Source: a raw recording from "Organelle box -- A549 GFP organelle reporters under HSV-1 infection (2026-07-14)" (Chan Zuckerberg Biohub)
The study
Live A549 human lung adenocarcinoma cells, each well carrying one GFP-tagged organelle marker, are left uninfected or given mCherry-tagged herpes simplex virus 1 (HSV-1) at MOI 3 and imaged on a spinning-disk confocal every 3 hours.

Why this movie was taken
It is one of 32 infected fields (wells C6, D6) filmed with this marker, alongside 17 uninfected fields (A6, B6); it was not chosen for what it shows and may be uneventful. This field is from infected well D6. Top left: GFP-tagged ATP1B3, a plasma membrane marker, as a maximum projection that may not span the cells' whole depth. Top right: label-free phase, one plane. Bottom left: the virus's mCherry, which fills infected cells, one plane. Bottom right: Hoechst (DNA), one plane. There are only 6 frames, at 0, 3, 6, 9, 12 and 15 h after virus was added, so cells can move, divide or detach unseen between them. Scale 0.351 µm per pixel. Fluorescence is shown with gamma 0.7 and fixed contrast; the brightest parts can saturate. Bleaching, drift and focus are not corrected.

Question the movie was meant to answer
Do the plasma membrane marker, cell shape, nuclei and viral mCherry signal change over 15 h after HSV-1 is added, and if so when and in which cells?

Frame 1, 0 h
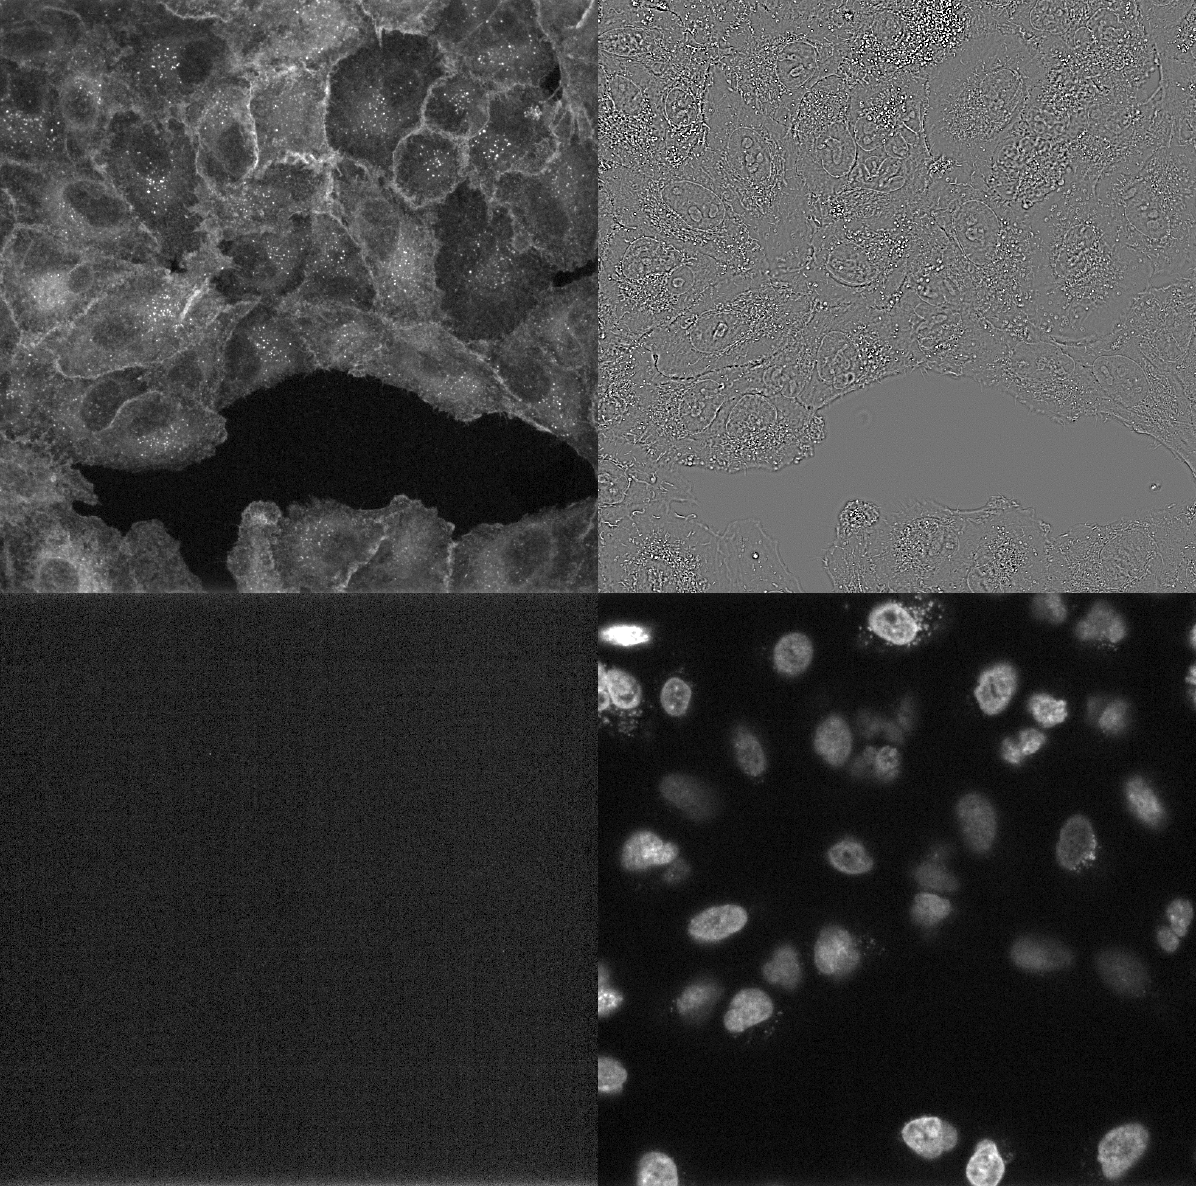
These A549 lung adenocarcinoma cells form a spread epithelial sheet, and the experiment asks how HSV-1 remodels their surface. ATP1B3 is the β3 subunit of the Na⁺/K⁺-ATPase. It helps the catalytic α subunit fold and reach the plasma membrane, where the pump maintains the ion gradients that set cell volume and membrane potential. In other work, HSV-1 fuses with host membranes, delivers its DNA to the nucleus, takes over transcription, and later sends glycoproteins and new virions through the secretory and endocytic membranes. mCherry should therefore appear only once a cell expresses viral genes.

At 0 h no cell shows mCherry above background, as expected before viral expression; this cannot tell us which cells have already taken up virus. ATP1B3 outlines many cell–cell contacts, where two membranes meet, and covers the thin, ruffled margins bordering a cell-free gap. It also marks intracellular puncta, probably endosomes, lysosomes or secretory carriers, and its level differs between neighbours. The cells are flat and attached, with nucleoli visible in phase. Most nuclei are smooth ovals, but several are lobed or clustered and a few cells have Hoechst-positive specks outside the nucleus, so these irregularities predate any visible infection.

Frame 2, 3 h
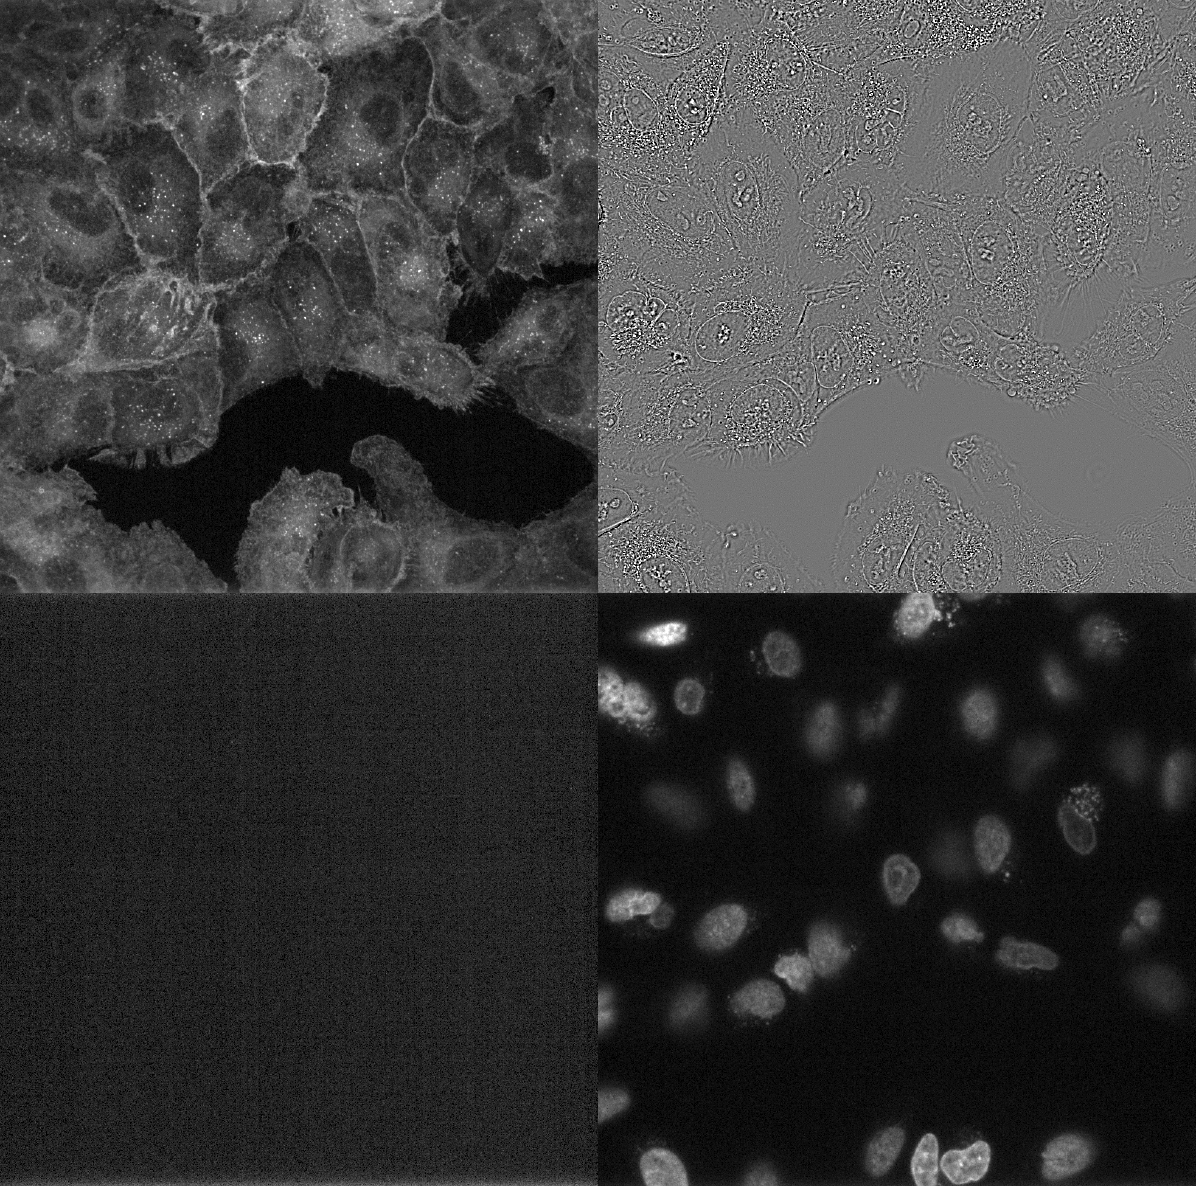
The sheet is rearranging while viral reporter expression remains undetectable. At 3 h no cell has mCherry above background, but HSV-1 may already be inside: in other work, immediate-early transcription starts within the first hours, and a fluorescent protein must also accumulate and mature.

Cells bordering the gap have moved. On the upper right the sheet has pulled apart, widening a small opening, and spiky ATP1B3-positive fibres fringe several margins, probably left attached as edges retracted. Opposite, a cell has pushed a broad protrusion into the gap. ATP1B3 still marks contacts and puncta, and one cell now carries bright surface folds or ruffles. Uninfected A549 cells also migrate and ruffle, so none of this need be viral.

A few nuclei now show a Hoechst rim around a dimmer interior. This could be early chromatin margination, but one nucleus already looked similar at 0 h and the single plane shifts in focus, so it remains tentative.

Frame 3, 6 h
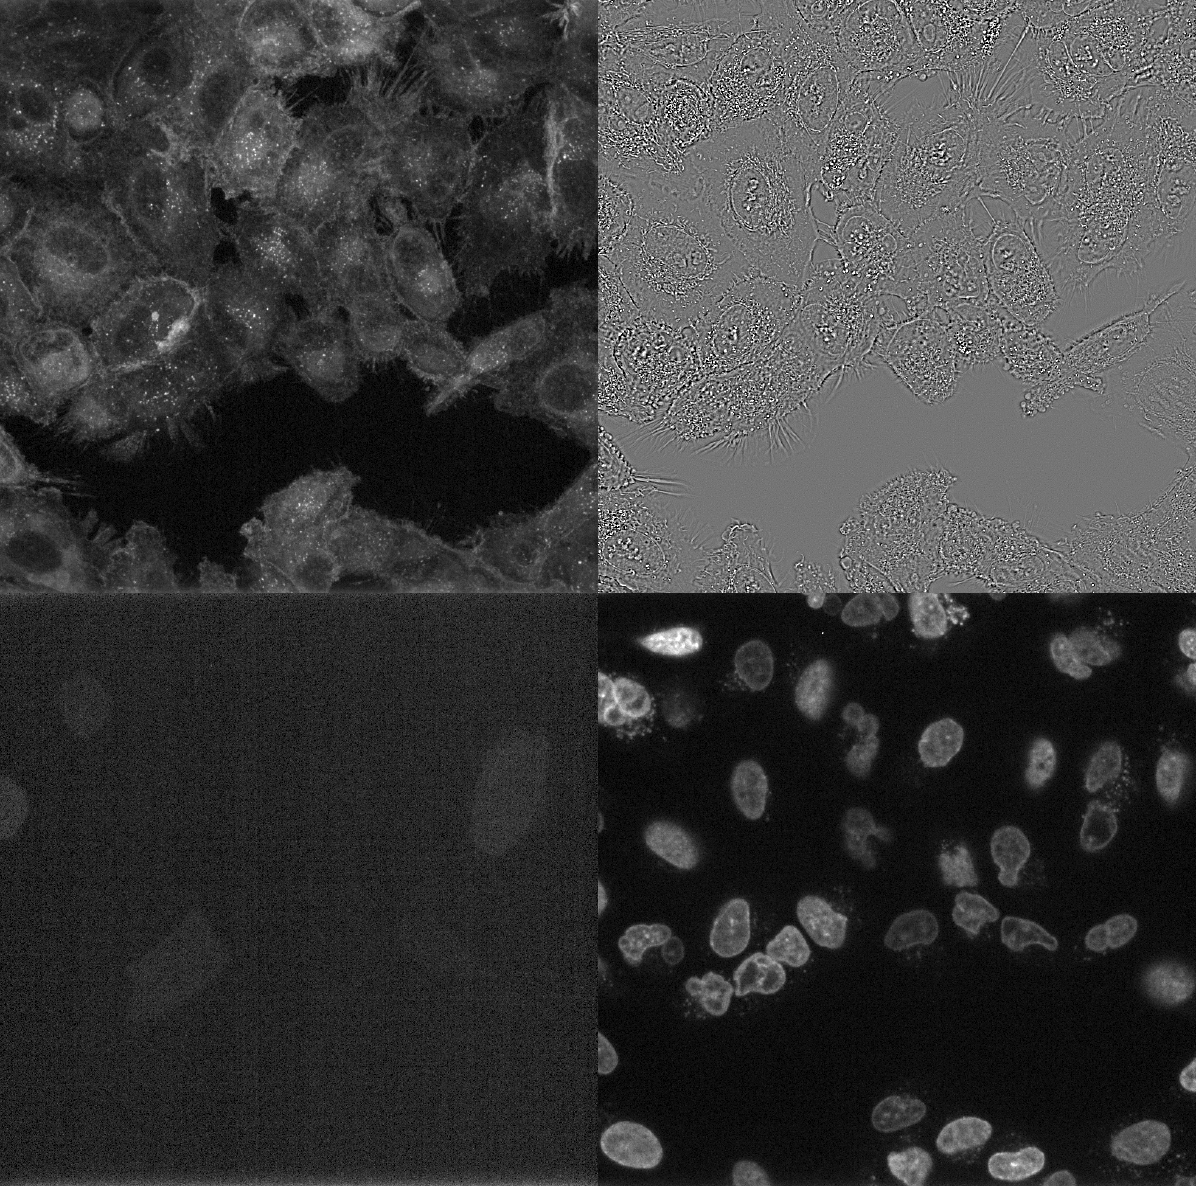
Viral gene expression has become detectable: at 6 h about four cells carry faint mCherry through most of their area, while the rest stay at background. This staggered onset probably reflects differences in genome dose and cell state; dark cells may still be infected.

Two of these cells, one at the gap margin and one on the far side of the sheet, contain nuclei with a Hoechst rim around dark interior spaces. That strengthens the earlier tentative reading of chromatin margination: in other work, HSV-1 replication compartments coalesce and push host chromatin outward (PMC6832731, about 4 h in Vero cells). A few mCherry-dark cells have rims too. Sharper focus contributes, but such rims are almost absent from uninfected fields at this time, so some dark cells are probably infected ahead of visible reporter. A third positive cell looks compact and rounded.

The sheet is loosening more widely. New openings separate cells, retraction fibres fringe their edges, and ATP1B3 outlines fewer continuous contacts, with puncta clustered near many nuclei. Ordinary migration does not explain the openings well, since uninfected sheets are closing their gaps at this age. ATP1B3 has dimmed by about 40% within cells, against 13–18% in two uninfected fields, so bleaching is at most part of it; internalised pump, lower synthesis or altered cell thickness could supply the rest. mCherry-dark cells share both changes.

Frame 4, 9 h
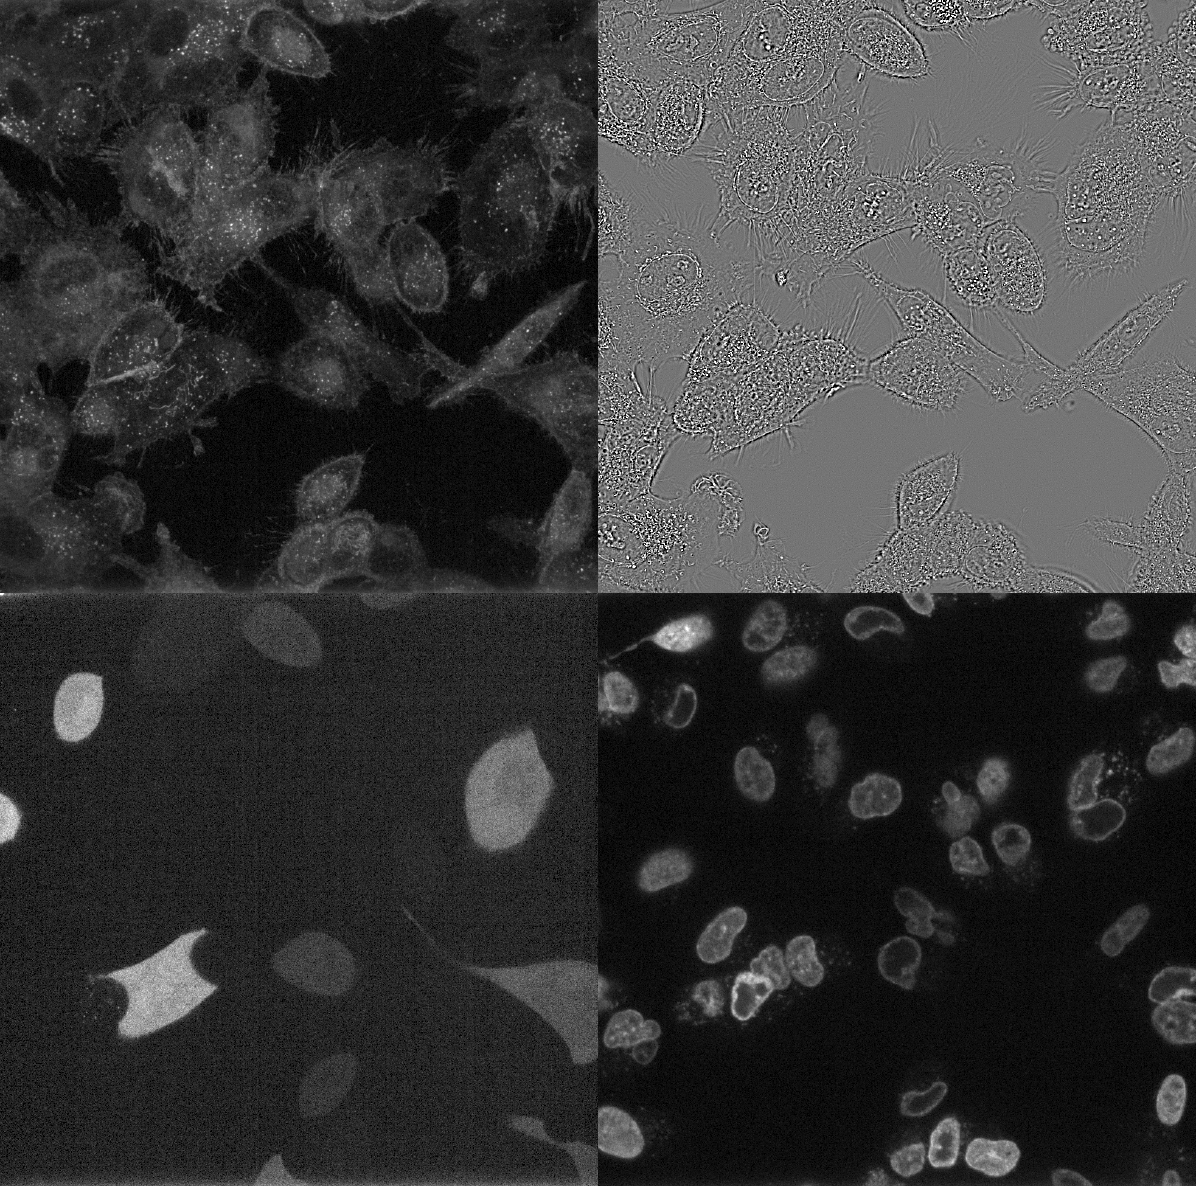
Viral expression has risen steeply and spread to more cells. The cells that were barely positive at 6 h are now the brightest, consistent with early onset followed by several hours of reporter accumulation, while fainter newcomers bring the total to about eleven. These could be slower infections from the inoculum; spread from neighbours is not needed to explain them. A small, otherwise dark cell pressed against the brightest one holds a few mCherry specks, possibly material taken up from that neighbour.

Nuclear remodelling now tracks infection more closely: most clearly positive cells with a visible nucleus, including several newcomers, have a thin Hoechst rim around a dark interior. This strengthens the reading that expanding replication compartments displace host chromatin, although viral DNA itself is not labelled.

The sheet has split into islands joined by thin bridges and fringed with retraction fibres. Several positive cells are compact ovals or spindles, probably reflecting loss of adhesion and cytoskeletal tension, but mCherry-dark neighbours have retracted too. ATP1B3 persists at surfaces, some contacts and puncta in positive cells, and the brightest cell also carries it in long internal tubules. Its signal within cells has fallen by about half since 0 h, roughly twice the loss in uninfected fields, so bleaching alone is unlikely. Neither selective removal of the pump from the surface nor lower synthesis is shown directly.

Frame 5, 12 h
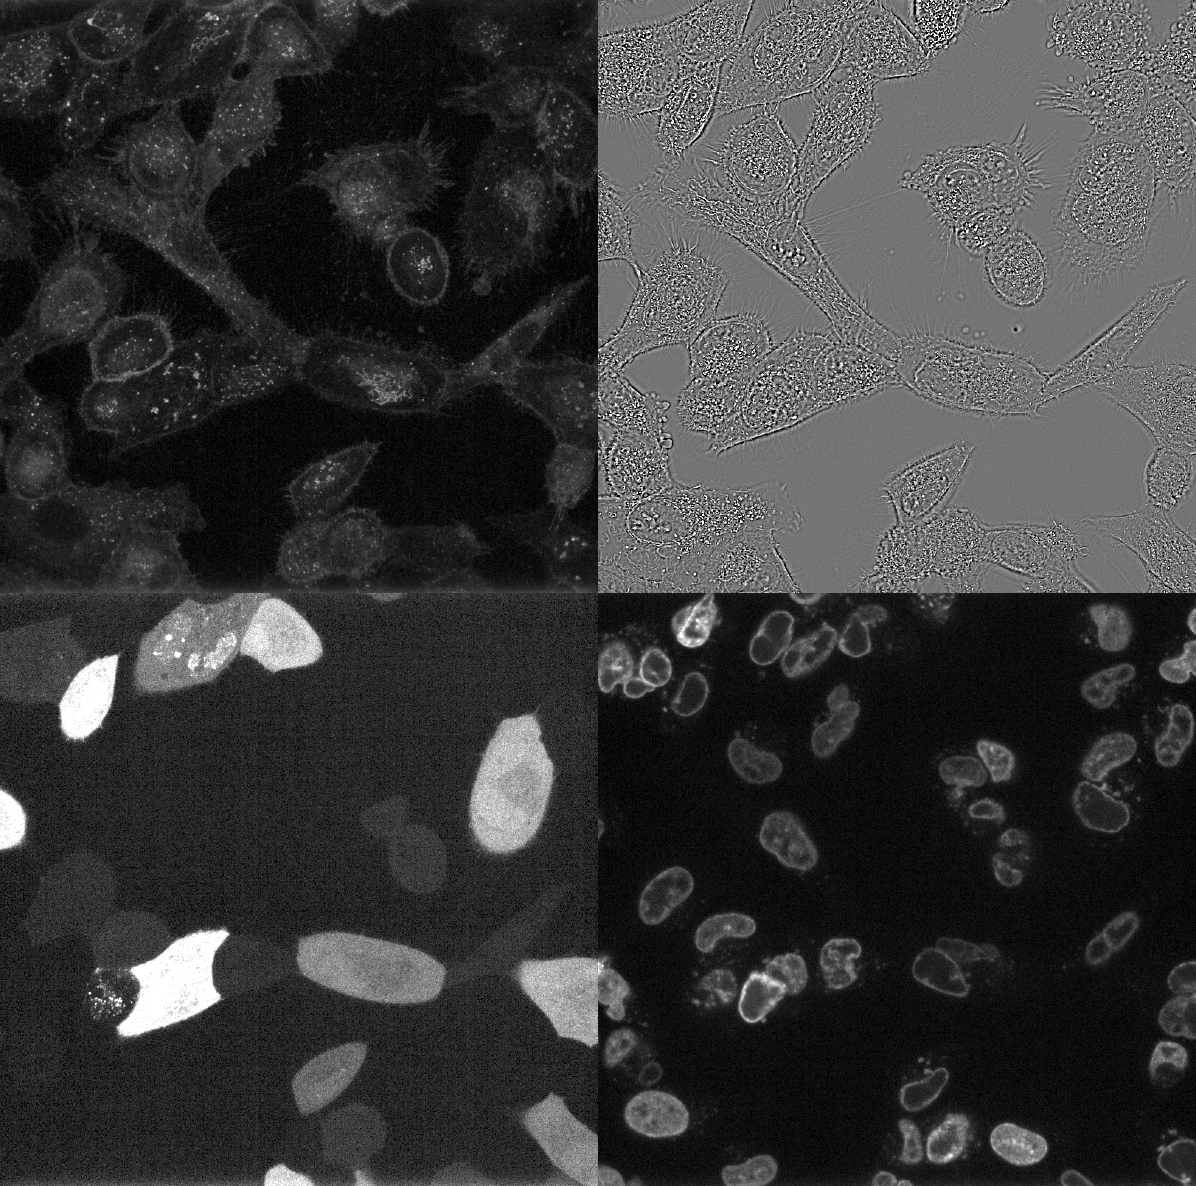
Infection has begun to join cells. The round expresser at the gap and its mCherry-dark neighbour with lobed nuclei, separate at 9 h, have probably fused: one oval body of about 960 µm², twice the area positive before, now holds both sets of nuclei with mCherry spread throughout and no ATP1B3 boundary between them. In other work, HSV-1 gB, gD and gH/gL at the surface suffice to fuse cells (PMC10892784).

About twenty cells now carry mCherry, covering roughly half the area of the sheet, with a new faint cohort. Delayed expression from the inoculum or early spread could explain it. One cell, barely positive at 9 h, has diffuse mCherry plus bright foci and patches inside the outlines of its two rimmed nuclei. These may be reporter in nuclear compartments, though a vesicle just above the nucleus remains possible. The small dark cell beside the brightest one holds many more mCherry puncta, possibly material taken up into lysosomes.

ATP1B3 is being redistributed: several positive cells concentrate it in puncta beside or over the nucleus while keeping a surface outline, and in the fused body it forms a dense tangle of tubules. This suggests pump held in endosomal or Golgi membranes; HSV-1 draws its envelope from recycling endocytic membranes (PMC8262985). Hoechst rims persist around enlarged dark interiors.

The sheet has opened further, to about a quarter cell-free. A mostly mCherry-dark group has stretched into a long strand, so retraction is not confined to visible expressers.

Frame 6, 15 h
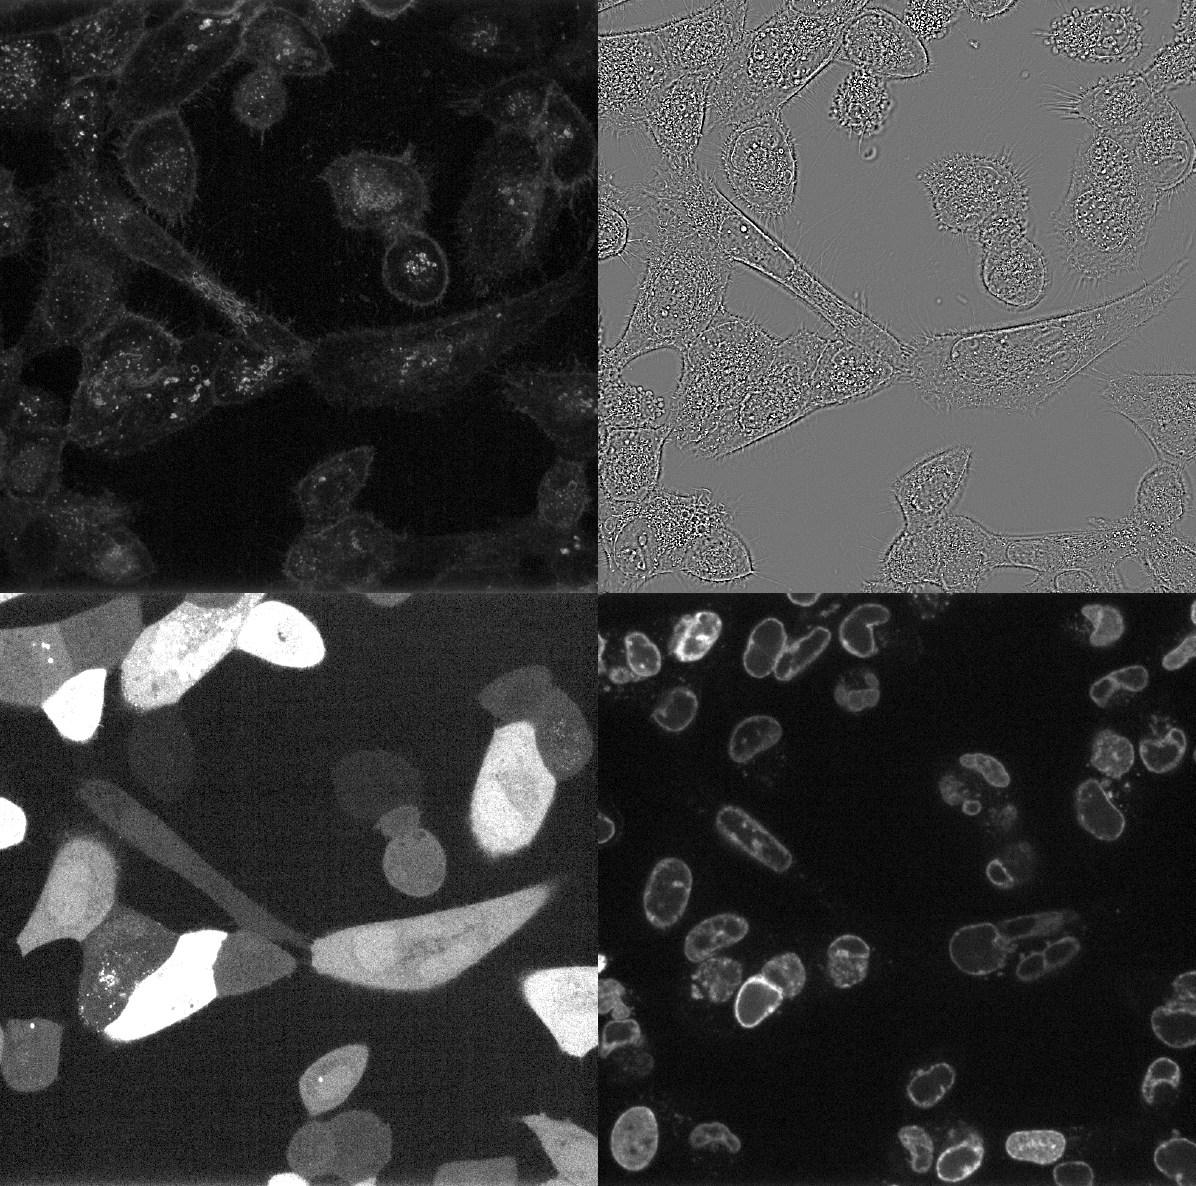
Infection is still advancing, and cells continue to fuse. The large positive oval body and its faint spindle-shaped neighbour at 12 h now form one elongated body with evenly spread mCherry and no clear ATP1B3 boundary. It covers about 1,650 µm², close to the two together, and contains the large rimmed nucleus, the lobed one and the spindle's two-lobed nucleus, so it is probably a syncytium of three cells. Beside the brightest cell, the faint oval cell and the small punctate one have probably fused too: the bright ATP1B3 line that divided them is gone, and diffuse mCherry and puncta now surround both nuclei. Fusion therefore accounts for the punctate cell's new diffuse signal as well as its own expression would. Overlap unseen between frames remains possible for both.

Most cells now express mCherry. Its rise in the strand cell and in the other neighbour of the brightest cell, which keeps a sharp border, suggests that some earlier dark, retracting cells were already infected, though spread could contribute. The cell with mCherry foci at 12 h is now bright throughout, most of all over its nuclei; the signal is partly saturated there, so whether the foci persist cannot be told.

Hoechst rims are more widespread. ATP1B3 persists in surface outlines and perinuclear puncta, and the strand cell now shows tubules, arguing for redistribution over complete loss. One mCherry-dark cell has detached from the strand and rounded up, so retraction still is not exclusive to visible expressers.

